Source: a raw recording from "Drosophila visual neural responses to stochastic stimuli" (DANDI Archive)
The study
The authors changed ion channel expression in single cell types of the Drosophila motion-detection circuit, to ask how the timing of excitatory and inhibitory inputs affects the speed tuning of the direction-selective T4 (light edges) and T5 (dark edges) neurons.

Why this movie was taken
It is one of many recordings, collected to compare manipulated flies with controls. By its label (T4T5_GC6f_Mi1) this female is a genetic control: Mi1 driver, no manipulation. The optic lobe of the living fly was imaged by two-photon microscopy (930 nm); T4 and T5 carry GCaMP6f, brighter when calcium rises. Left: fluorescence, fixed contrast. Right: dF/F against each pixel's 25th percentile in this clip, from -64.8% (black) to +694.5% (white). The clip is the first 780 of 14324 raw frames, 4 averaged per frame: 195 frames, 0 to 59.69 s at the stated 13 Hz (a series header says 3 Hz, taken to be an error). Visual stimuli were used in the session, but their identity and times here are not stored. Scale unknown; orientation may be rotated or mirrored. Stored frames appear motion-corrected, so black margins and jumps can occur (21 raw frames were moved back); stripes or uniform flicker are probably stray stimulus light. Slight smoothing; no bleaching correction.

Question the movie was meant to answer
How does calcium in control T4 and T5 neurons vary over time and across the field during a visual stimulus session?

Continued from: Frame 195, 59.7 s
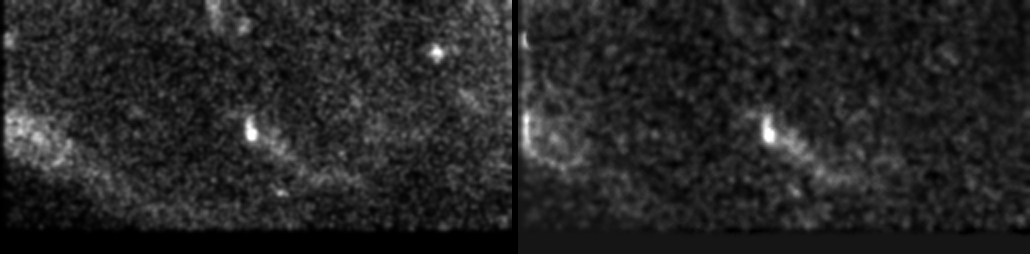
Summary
T4 and T5 neurons signal local motion by comparing excitation and inhibition that arrive with different timing. When depolarised they admit calcium, which GCaMP6f reports with some lag. For most of this minute the population stayed near its low-calcium state, broken by brief responses that follow a regular 24 s schedule.

Two interior sites rose together at 8.9, 32.6 and 56.6 to 57.2 s, each time as a diffuse glow, probably stray stimulus light, began to climb. Interior sweeps followed: away from the lower border at 11.1 to 12.6 s, toward it at 33.5 to 34.8 s, and away again from 59.1 s to the end. The oblique band rose with them, peaking at 12.6 and 33.5 s and still rising when the clip ended. While the glow fell, interior sweeps ran away from the lower border at 23.4 to 24.6 s and toward it at 45.5 to 46.8 s, without the band. Edges crossing the retinotopic map probably drove the sweeps; channel closure and calcium clearance probably ended them.

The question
The movie answers much of it. Calcium in these control neurons is sparse in time and patchy in space: single sites usually stay high for a few tenths of a second, the band for one to two seconds with a tail of several seconds after 13 s. Five interior sweeps show place-to-place variation; 12.3 to 13.2 and 33.5 s show the strongest band responses, and 38.8 to 45.2 s a quiet state under a steadily high glow. Steady-spot position argues against displacement for these events, but movement dominates 26.2 to 28.9 s. Other flies in the dataset show the same rise and fall of the glow, and activity near the same times, so visual causation is probable although the stimulus itself is not stored. The movie cannot give stimulus direction, contrast or speed tuning, nor separate T4 from T5 with certainty. One fly shows no Mi1 effect.

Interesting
1. Interior activity ran away from the lower border near 12, 24 and 59 s, but toward it near 34 and 46 s, and the two directions used neighbouring strips about a tenth of the field's width apart. These may be adjacent lobula plate layers, which hold T4 and T5 terminals of opposite preferred direction (PMC5582866). The offset is fairly certain, the identity of the layers is not. Aligning stimulus records and imaging identified layers would test this.

2. The oblique band responded only to sweeps during rising glow, and was silent near 24 and 46 s while the glow fell and the interior still responded. A light edge followed by a dark edge would do this if the band holds T4 dendrites and the interior both cell types. The pattern is fairly sure, with two silent events against two complete and one unfinished response; a band whose receptive fields the later edges missed is the alternative. T4-only and T5-only lines would decide.

3. The same two interior sites rose at the start of each cycle, up to two seconds before any sweep. They may detect the edge's first appearance or a change of light, or see a part of the visual field where each stimulus begins. The repetition is certain, its cause a guess. Receptive-field mapping of these sites would tell.

